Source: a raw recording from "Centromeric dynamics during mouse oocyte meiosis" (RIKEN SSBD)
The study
Confocal time-lapses of mouse oocytes in meiosis, on SUMO, PIAS ligases, Sgo2 and PP2A at centromeres, and on centromeric cohesion. Other recordings use CENP-C fused to PIAS1 or to a dominant-negative (C350S) PIAS1, and oocytes of Sgo2+/+ or Sgo2-/- genotype.

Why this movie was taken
It is one raw recording of many in the collection, and was not chosen for what it shows. The oocyte is Sgo2+/+ and expresses mNeonGreen-CENP-C with no PIAS1 attached, probably as a control for the PIAS1 fusions. It is one of two recordings in its session, probably consecutive parts. Left: fluorescence, a maximum projection of 21 planes 1.2 µm apart, so depth is lost; green is mNeonGreen-CENP-C (CENP-C targets kinetochores), magenta is H2B-mCherry (chromosomes). Right: transmitted light, middle plane only. Each field is 30 µm wide (0.068 µm per original pixel). There are only 3 frames, about 1.8 min apart, from 0 to 3.594 min; the meiotic stage at the first frame is not recorded. Whole-field jumps are probably the microscope re-centring. Images are smoothed, gamma 0.8, with fixed contrast per channel; bleaching is uncorrected.

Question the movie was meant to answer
How, if at all, do the chromosomes and the CENP-C signals change in position and arrangement over these few minutes in an Sgo2+/+ oocyte?

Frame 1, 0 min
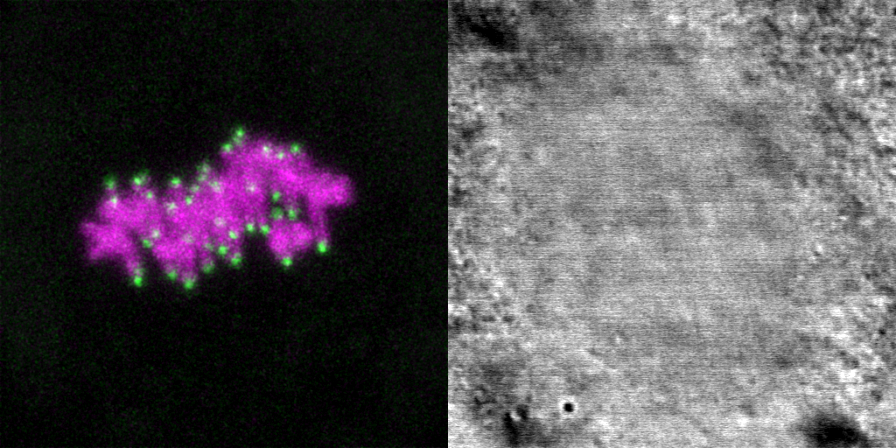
The oocyte holds its chromosomes in one compact, elongated plate, most likely late prometaphase or metaphase of meiosis I, although the stage was not recorded. At this stage a mouse oocyte normally has 20 bivalents, homologues joined by chiasmata and arm cohesion. Sister kinetochores act as a unit, so the spindle pulls homologues toward opposite poles while cohesion resists. At anaphase I separase cleaves arm cohesin, whereas Sgo2 recruits PP2A to protect centromeric cohesin and keep sisters together until meiosis II. This oocyte has normal Sgo2, and its CENP-C carries no PIAS1, so it probably provides a baseline for kinetochore positions when SUMO ligase is not targeted there.

The H2B-labelled chromosomes span about 18 µm, and many CENP-C foci line both long edges, often at the tips of protruding chromatin, as expected for telocentric chromosomes whose homologous kinetochores are pulled apart. That spacing argues against metaphase II, where sister kinetochores would lie close together near the midplane. Other foci overlie the chromatin or cluster in a gap near one end, which could reflect incomplete biorientation or simply depth lost in projection. No separated chromosome sets are visible, so anaphase has not visibly begun. The unlabelled spindle probably occupies the smooth, granule-poor cytoplasm seen in transmitted light.

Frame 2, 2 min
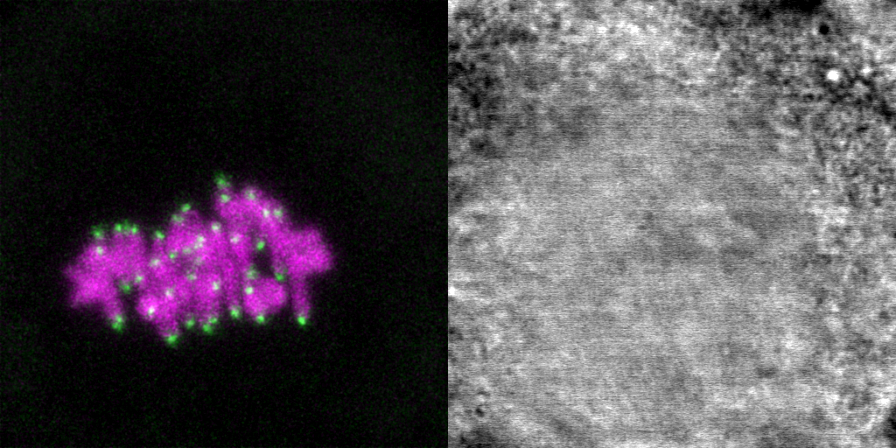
The spindle still holds the bivalents in one plate under opposing pulls, but individual chromosomes are being repositioned and the plate stretches slightly between the poles. It stays about 18 µm long, while the CENP-C foci span about 9.9 µm across it rather than 9.1 µm. No separated chromosome sets appear, so anaphase has not visibly begun.

The clearest change is at the notch in one long edge. Chromatin now fills it as a strand tipped by a CENP-C focus, probably a kinetochore from the base of the notch that moved about 2 µm poleward relative to its neighbours, trailing its chromosome. Roughly 1 µm/min would suit microtubule-driven adjustment of biorientation, though a bivalent turning in depth could look the same. On the opposite edge two neighbouring kinetochores also move about 1 µm outward with their chromatin, and two foci bordering the nearby gap part from about 1.6 to 2.5 µm.

The whole plate's shift is probably re-centring. It also tilts by about 4°, but one edge turns by about 7° and the other by little more than 1°, so simple rotation of the spindle or oocyte cannot explain it all; chromosomes must be shifting locally or turning in depth.

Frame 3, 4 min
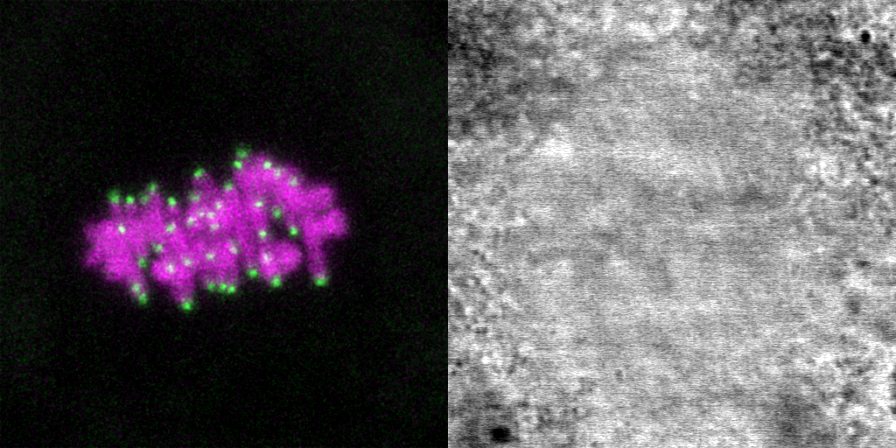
The oocyte still holds its bivalents under balanced tension, with smaller kinetochore movements than in the previous interval and no sign of homologue separation. The H2B plate remains about 18 µm long, and the span of CENP-C foci across it eases from about 9.9 to 9.4 µm. The kinetochore that tipped the new strand keeps its outward position. Cohesion therefore still appears to resist spindle pull.

Near the middle of the opposite long edge, two CENP-C foci spread from about 1.0 to 1.7 µm apart. The outer one keeps pace with its neighbours at the tip of a now clearer chromatin strand, while the inner one lags toward the midplane. Near one end, the two foci bordering the gap approach again, from about 2.5 to 1.6 µm, undoing their earlier parting. Such reversible, submicron-per-minute movements would suit chromosomes oscillating on dynamic kinetochore microtubules, but turning in depth could look the same.

The plate tilts back by only about 2°, one edge again turning more than the other, so little of the change needs rotation of the whole spindle or oocyte. Under four minutes cannot distinguish stable metaphase from late prometaphase, or show whether anaphase follows.

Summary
In meiosis I, spindle microtubules pull homologous kinetochores toward opposite poles, while chiasmata and arm cohesion hold each bivalent together. Sgo2-recruited PP2A protects centromeric cohesin so that sisters stay paired after anaphase I (PMC5612927). This Sgo2+/+ oocyte is most likely in late prometaphase or metaphase I.

At 0 min its chromosomes form one plate about 18 µm long, with CENP-C foci along both edges and others overlying the chromatin. By 1.8 min one kinetochore has apparently moved about 2 µm outward from the base of a notch, carrying chromatin with it, while a neighbouring focus stays behind. Two kinetochores on the opposite edge move about 1 µm outward, and the plate widens slightly between the poles. At 3.6 min the new strand persists and the widening partly reverses. The two opposite-edge foci have spread from about 1.0 to 1.7 µm apart.

The plate tilts by about 4° and then back by about 2°. Its two edges do not tilt equally, so local rearrangement or turning in depth must contribute besides any rotation. Homologues never visibly separate, consistent with intact cohesion.

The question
The movie answers this partly. All three frames show a plate of nearly constant length with CENP-C on both edges, so the overall arrangement is stable. Most kinetochores shift by only about 0.3 µm per interval relative to the plate, and a few by about 1–2 µm, most clearly at the notch between 0 and 1.8 min and at the opposite mid-edge in both intervals. Whole-plate displacement is probably mostly re-centring.

Projection hides depth, and 1.8-min spacing makes the identity of crowded foci uncertain. In another oocyte of this session, an equally short recording matches the opening of a seven-hour one, in a prometaphase-like arrangement. This clip may likewise come from the session's start, which would favour meiosis I, but its exact stage, anaphase timing and what Sgo2 contributes remain unanswered. One oocyte offers only a short baseline, without the PIAS1 or Sgo2-/- comparison.

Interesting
1. The plate widens and then partly narrows. The span of CENP-C foci across it goes from about 9.1 to 9.9 to 9.4 µm, and at one end selected edge foci go from 9.5 to 10.7 to 10.0 µm. Two foci bordering a gap likewise part and approach again, from 1.6 to 2.5 to 1.6 µm. This could be breathing under changing microtubule force, since chromosomes oscillate in mouse oocytes, more in the inner part of the spindle equator (PMC12457643), or turning in depth. Confidence is low, because these foci may not be homologues. Tracking kinetochores in 3D every 10–20 s would test it.

2. Some foci form close doublets. One on an edge goes from about 1.3 to 1.0 to 0.75 µm apart and changes orientation. They could be partly individualised sister kinetochores or merely neighbouring bivalents; confidence is low. Higher-resolution 3D imaging with a sister-cohesion marker, compared with Sgo2-/- oocytes, could distinguish these.

3. Several foci overlie mid-plate chromatin in every frame. They may belong to bivalents lying obliquely in depth or not yet bioriented. Their persistence is fairly clear, their cause uncertain. Unprojected stacks with labelled microtubules, plus staining of cold-stable attachments, would help.

